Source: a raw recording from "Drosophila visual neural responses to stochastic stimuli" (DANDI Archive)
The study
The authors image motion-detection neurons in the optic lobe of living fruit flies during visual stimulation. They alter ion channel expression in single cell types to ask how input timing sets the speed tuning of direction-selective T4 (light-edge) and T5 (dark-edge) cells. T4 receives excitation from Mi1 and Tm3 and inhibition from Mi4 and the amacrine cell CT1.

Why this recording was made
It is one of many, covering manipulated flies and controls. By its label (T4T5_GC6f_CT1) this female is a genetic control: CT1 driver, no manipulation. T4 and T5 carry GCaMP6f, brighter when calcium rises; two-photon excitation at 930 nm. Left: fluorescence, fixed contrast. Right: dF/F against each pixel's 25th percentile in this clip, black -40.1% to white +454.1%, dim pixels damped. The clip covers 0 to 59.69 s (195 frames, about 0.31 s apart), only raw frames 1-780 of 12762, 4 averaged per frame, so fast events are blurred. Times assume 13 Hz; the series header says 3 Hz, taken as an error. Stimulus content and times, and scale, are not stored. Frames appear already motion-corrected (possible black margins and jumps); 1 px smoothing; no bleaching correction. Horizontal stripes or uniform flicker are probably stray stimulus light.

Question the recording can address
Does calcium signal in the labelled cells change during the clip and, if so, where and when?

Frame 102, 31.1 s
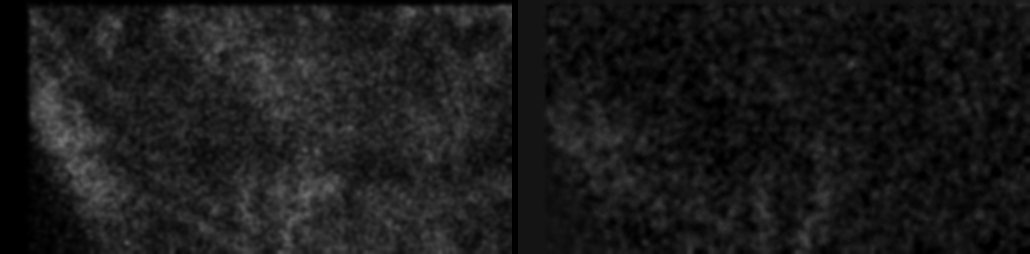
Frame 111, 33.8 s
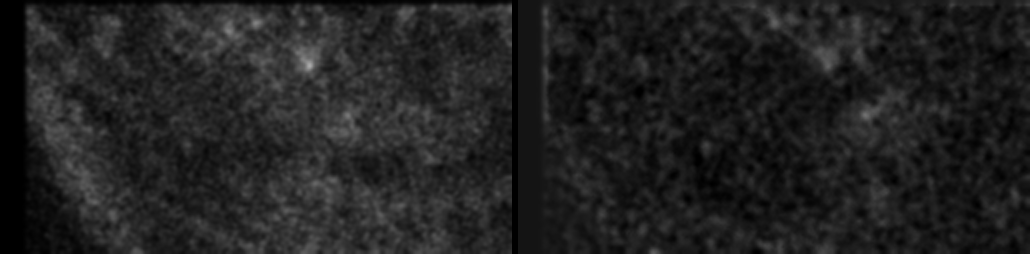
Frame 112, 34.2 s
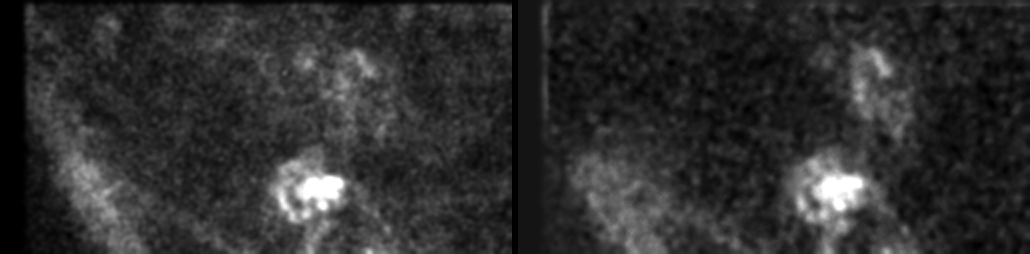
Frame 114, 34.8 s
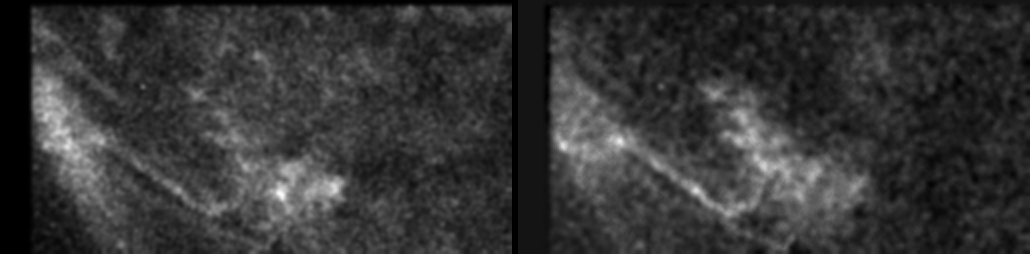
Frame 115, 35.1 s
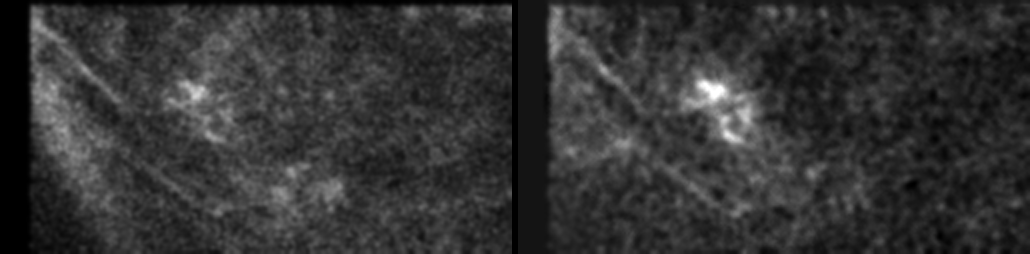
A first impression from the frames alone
A slow sequence of local activity repeats in the dark phases, before the light rises. In two dark phases about 24 s apart, sites become active in a similar order: upper punctum (27.7 and 51.4 s), curved band with lower central arbors (about 30 to 32 s and 53 to 56.6 s), then upper patch (32.3 to 33.5 s and 57 to 58.5 s). The end of the first dark phase shows a compatible fragment (band at 7.7 s, upper pair at 8.3 s). Most of this precedes the stray-light rise. In the later phase, activity in the band and its fibres shifts toward the upper end over about 4 s, several times slower than the fast waves. Purely spontaneous activity should not keep this schedule. Low-light or balanced-contrast motion that adds little stray light, slow recovery after the dark edge, or fly behaviour are possible; all are inference from two and a half cycles.

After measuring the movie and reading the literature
Dark-interval activity only partly repeats; its end is light-locked
Weak local calcium events occur in one fly's motion-detecting cells while stray stimulus light is low, but only two of three dark intervals resemble each other, the last step comes with the returning light in all three, and no other fly tested shares the timing of the earlier steps.

The decisive tests could not be run: later cycles, the stimulus log and a dark control are unavailable. Those I could run give a split answer. The events are real, the schedule is not established, and the end of the sequence is locked to the light.

In this fly the upper punctum rises to three or four times its resting signal at 27.7 and 51.4 s, the curved band brightens at about 30-32 and 53-57 s, and the upper pair and adjacent spot follow. Nearby structure stays flat and image drift correlates weakly with the signals. Activity in the band moves slowly toward its upper end in both intervals.

The repeat is loose. Four sites keep the order punctum, band, then pair and adjacent spot in 2 of 2 later intervals, but two arbors, a right-hand arbor and a fibre change place or drop out; overall rho is 0.43 (p 0.29, n=8). A tile test finds a small resemblance (r 0.17, spatial null maximum 0.13), which a common time shift does not support (rank 3 of 19). The first dark interval hardly matches.

The pair and adjacent spot are different. They rise within 0.3 s of the light's first rise, measured in the other five flies, in 3 of 3 cycles; none of 187 shifted traces does as well. The punctum and band show no such locking. The simplest reading is a response to a light edge entering the field, since some laboratories start T4/T5 sessions with moving edges. That remains inferred. The large wave reverses order between cycles in this fly, and reversed order wins in 4 of 6 flies, forward in 2, so alternating direction is likely but not shown for every fly.

The other movies share the light schedule (5 of 5), but 0 of 5 match the timing of the early dark activity, and two are almost silent. Only 2 of 5 raise their activity at every first light step; I do not claim that step for all flies.

Evidence also points the other way. Four of six flies show more D2-D3 resemblance than the spatial null, sharing across all six is p 0.08, and three of three CT1 controls rise together at 41-46 s with no light change (p 0.0085 before correction for ten comparisons). The stimulus may therefore hold motion that stray light does not reveal.

Averaging and smoothing cannot make these events, but the short excerpt can make a chance repeat look like a schedule. What is seen is loosely recurring activity in 2 of 3 dark intervals of one fly, ending in a light-locked response. Its cause is untested, and the source paper could not be opened.

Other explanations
Probabilities overlap with the mixture, which leaves the cause of the early steps open.
1. Motion adding little stray light drives the early steps (about 35%). For: at 41-46 s three of three CT1 controls rise together without a light change (mean pair r 0.78, p 0.0085; one of ten comparisons, so about 0.09 after correction); 4 of 6 flies exceed the spatial null for D2-D3. Against: dark timing matches in 0 of 5 flies. Receptive fields differ, so this is not decisive.
2. Unstructured ongoing activity with a chance match (about 30%). For: two intervals only, order p 0.29, slow band or arbor events also in bright plateaus at 17-20 and 42-47 s. Against: spatial-shift null exceeded in this fly.
3. Rebound or slow recovery after the dark edge (about 10%). For: D2 and D3 follow a fall in light; D1, with no fall inside the clip, is nearly empty until its step. Against: band starts about 4.5 s after the fall in D2 and 2.5 s in D3, and recovery alone predicts no travelling shift.
4. Movement or behavioural state (about 10%). For: image shift at 27.4-27.7 s. Against: weak margin correlation. Not testable further.
5. Drift, focus, stray light or processing (under 5%): local, fibre-shaped sites; nearby structure flat.

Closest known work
Nearest opened: PMC13211874 (passages). T4/T5 recordings always start with ON and OFF edges in four directions at 20 deg/s to select terminals. Same: a starting edge series would explain the light and dark sweeps. Different: other laboratory and screen; the passages read report no dark-interval sequence.
PMC8769539 (opened, passages): GCaMP6f in T4/T5 terminals, moving ON and OFF edges, retinotopic maps. Same: edge-driven responses. Different: trial averages; nothing on activity between edges in what I read.
PMC8371135 (opened, one setup passage) and PMC7069908 (opened, passages of a review): nothing found on ongoing T4/T5 activity.
PMC5582866, PMC3012687, PMC3810598: search results only, not opened.
Left as new: only the loose recurrence and slow band shift in two dark intervals of one fly. Searching covered titles and abstracts of open papers only.

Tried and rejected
TESTS THAT COULD NOT BE RUN: later cycles of the recording, stimulus log, constant darkness, behaviour.
Image motion rejected as main cause. Separate time shifts per spatial block gave p near 0 for D2-D3, but destroy shared timing and are too lenient; the spatial-shift null is also somewhat lenient because active sites cluster. Upcoming edge direction as driver of matching dark phases: not supported in this fly (if edges do alternate, D1-D3 share a direction yet r is 0.09; D2-D3 do not, r 0.32). Positive control: the tile test finds the reversed fast waves (0.65) and the 48.6 s return in 5 of 6 flies.
In this fly the total number of active tiles rises clearly at 2 of 3 light steps; the third changes little (10.3 to 11.7), though pair and adjacent spot rise.
My first draft said other flies begin at the first light step; the count is 2 of 5, and I narrowed it. Checks stopped on script errors; a check after printing the results cited.
PROCESSING: four-frame averaging (0.31 s) and smoothing blur fast events and probably slow the measured fast waves, but cannot create separate local events or set their times 24 s apart. Eight-bit display limits weak signals. I used the fluorescence panel, not dF/F. A single plane can miss or gain activity. Excerpting is the main risk: 780 of 12762 raw frames give about two and a half cycles, so a chance repeat could look like a schedule.

